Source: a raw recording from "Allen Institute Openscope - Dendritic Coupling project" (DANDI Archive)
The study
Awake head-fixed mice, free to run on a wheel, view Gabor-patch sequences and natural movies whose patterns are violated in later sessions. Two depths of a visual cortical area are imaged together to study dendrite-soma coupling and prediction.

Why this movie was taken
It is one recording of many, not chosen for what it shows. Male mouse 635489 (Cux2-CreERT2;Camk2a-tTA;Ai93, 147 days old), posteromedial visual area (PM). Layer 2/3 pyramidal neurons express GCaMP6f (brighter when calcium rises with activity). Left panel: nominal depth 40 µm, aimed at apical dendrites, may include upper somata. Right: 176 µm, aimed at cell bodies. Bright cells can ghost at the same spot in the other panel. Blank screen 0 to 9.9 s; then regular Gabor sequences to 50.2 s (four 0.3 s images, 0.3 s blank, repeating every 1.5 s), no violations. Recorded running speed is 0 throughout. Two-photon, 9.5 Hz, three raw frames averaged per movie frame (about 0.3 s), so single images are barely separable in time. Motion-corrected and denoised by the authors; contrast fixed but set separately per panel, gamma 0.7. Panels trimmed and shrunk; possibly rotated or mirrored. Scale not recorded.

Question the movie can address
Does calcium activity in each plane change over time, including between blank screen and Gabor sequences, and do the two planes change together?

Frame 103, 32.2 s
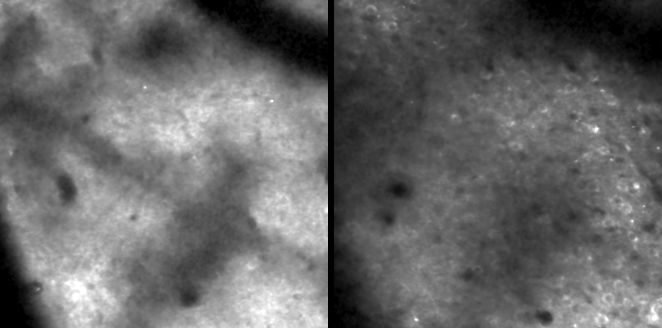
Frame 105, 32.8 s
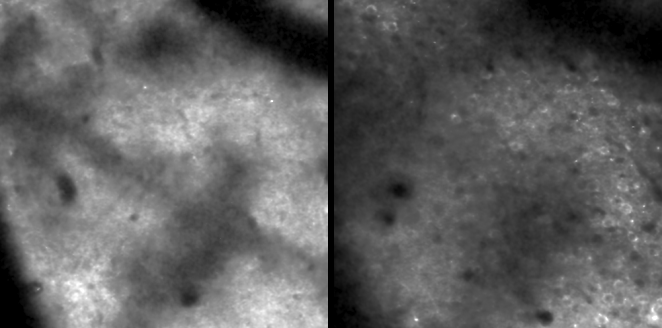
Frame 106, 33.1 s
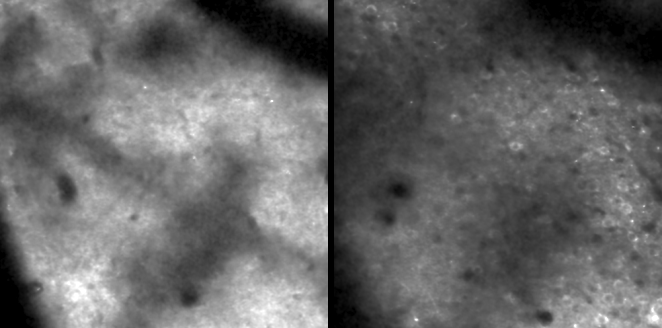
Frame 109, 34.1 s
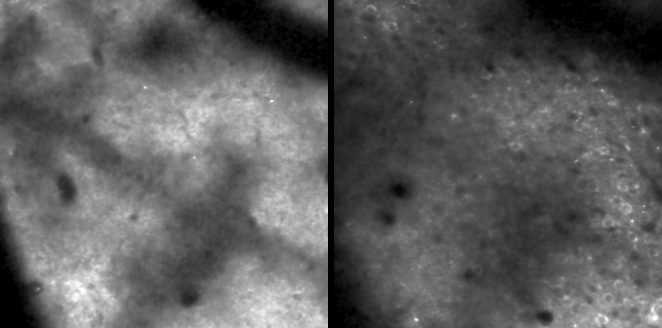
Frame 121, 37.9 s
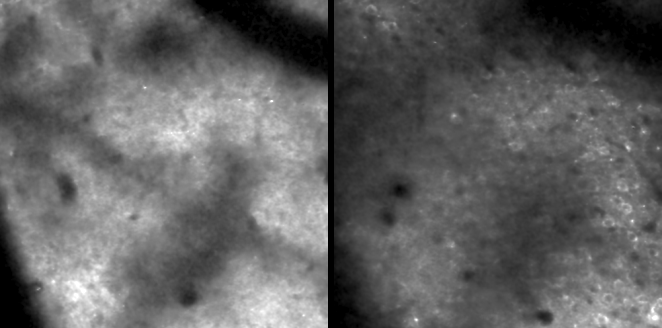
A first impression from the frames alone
Two sub-second population rises about 1.2 s apart, the second larger and recruiting scattered cells. Seen: the tuft mesh and the diffuse deep signal jump together by roughly 9% at 32.2 s and are back by 32.8 s. They rise again to roughly 10 to 13% at 33.4 s and are over by 34.1 s, while rings and vessels keep their contrast. At least seven distant deep profiles are bright at the second peak. Earlier and later Gabor repeats show nothing like it, and running speed is 0. Established: brief epileptiform events were reported in one of seven mice of this genotype (PMC5604087); synchronous volleys also occur in healthy quiet cortex. Inference: a short shared volley that returns with wider recruitment, either a normal synchronised state or a mild abnormal discharge.

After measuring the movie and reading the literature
Two brief activity bursts in resting visual cortex
In one mouse sitting still, nearly the whole imaged patch of visual cortex brightened for about two thirds of a second, twice within 1.3 seconds, while 7 and then 14 individual nerve cell profiles flashed; it happened once in one of six clips.

What cannot be tested comes first. There is no field potential, pupil, face video or full-rate trace here, so the cause of the event is open, and it is one pair of bursts in one clip of one mouse.

The pair itself is real. The field mean of both planes has two narrow peaks, at 32.2 and 33.4 s, 8 and 10% high in the shallow plane and 11 and 14% in the deep plane above display black level, each 0.6-0.7 s wide. Dark pixels stay flat and the image does not shift. Deep cells flash with each peak: 7 profiles, none at the trough, then 14, the most in the movie. This points to neural calcium and not a lamp or detector step.

The pair is not unique in size. A slower rise at 27.1 s is as large in the deep plane, and another occurs at 4.1 s. It stands out in speed: 0.11-0.16 above the signal 0.63 s either side, against at most 0.07 elsewhere in three clips of this mouse. It repeats in 0 of 5 other movies; one peak in another, walking mouse reaches 0.08.

Do the bursts use different cells? None of the 7 strongest first-burst profiles was strong in the second, which looked like separate recruitment. The chance test does not support that: 0.6 shared sites are expected at that threshold, and at a looser one 9 are shared against 3.3 expected. The low map similarity (0.08 and 0.19) is matched by 11 and 22% of ordinary frame pairs. I therefore drop it.

After the second burst both planes dim by 9-12% and vessel outlines are near their widest. Vasodilation is plausible, but vessel width also drifts at other times, and axial shift or reduced firing would fit.

Could processing have made it? Averaging three frames and the authors' denoising blur neighbouring frames, so widths are upper-bounded only by sampling and a sharper discharge could be hidden; neither step should create a rise in two separately imaged planes with cell-specific flashes. The 50 s excerpt limits any statement of rarity. Crosstalk bars conclusions about dendrite-soma coupling.

The likeliest account is a pair of synchronised volleys at the sharp end of shared neuropil fluctuation, as known in V1 (PMC5519560). Epileptiform activity has genotype precedent, 1 of 7 mice (PMC5604087), but those events recur at about 0.1-0.5 Hz; here one pair occurs in 150 s sampled. An unrecorded twitch or arousal change remains possible. The record does not mention the event and no paper on this dandiset was found. What is left as new is one sharp pair in area PM seen in two planes. The decisive check is amplitude against width in the full-rate sessions.

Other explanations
(1) Arousal change or small movement (whisk, posture), about 12%: wheel speed 0 does not exclude it; cannot be tested here. (2) Mild epileptiform discharge, about 8%. For: same genotype had 1 of 7 mice affected; sharp, over 10%, two events 1.26 s apart, and loose-threshold cell overlap above chance is what recurring recruitment would give. Against: 1 pair in three 50 s clips of this mouse, whereas published events recur at about 0.1-0.5 Hz and form a stereotyped amplitude-width cluster; equally large slow rises occur here; few cells flash. Decisive test (full-rate amplitude-width plot, field potential) not possible. (3) Axial brain motion or laser step, about 5%: against, cell-specific flashes, patchy maps, flat dark pixels, no lateral shift; but no z-stack exists to exclude axial motion, especially for the later dimming. Crosstalk and out-of-focus light do not explain the burst but bar any claim about dendrite-soma coupling; left and right burst maps agree at r 0.37-0.45.

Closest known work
Nearest: PMC5519560 (opened by passages): V1 layer 2/3 neuropil fluctuations coherent over at least 200 um, state-dependent and largely filtered out of cell output; cites Kerr 2005 for neuropil following the ECoG. Same: shared neuropil signal, sparse cells. Left as new: a sharp pair, in area PM, seen in two planes at once, n=1. PMC5604087 (opened by passages): mean-field two-photon traces can reveal epileptiform events; Cux2;Camk2a-tTA;Ai93 1 of 7 mice; same genotype and size; differs in recurrence and stereotypy. PMC5955878 (opened by passages): visual cortex cells join seizures variably, but neuropil is suppressed, the opposite of here. PMC6557841 (opened by passages): pairwise synchrony by cell type in awake V1. Abstract only: PMC6476345 (two populations alternate in synchronised states) and PMC8376248 (layer 2/3 ensembles).

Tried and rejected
Additive detector offset: rejected, dark pixels flat. Uniform gain or laser step: burst maps are patchy. Lateral motion: rejected. Stimulus locking: none shown. Different cells and territories: tested against chance and against other frame pairs, not supported. The split-pixel reliability of 1.00 in a check is uninformative because smoothing and denoising mix the halves; the 0.64-0.84 similarity to adjacent frames is inflated the same way. Map correlations of -0.65/-0.47 in a check were discarded, since frame 103 is the baseline for 107. Vessel widening: suggestive only; the largest vessel also widens at frames 57-80 without a comparable dimming, one vessel mainly shrinks when the field brightens (zero-lag r -0.5), and first crops were partly off-target.

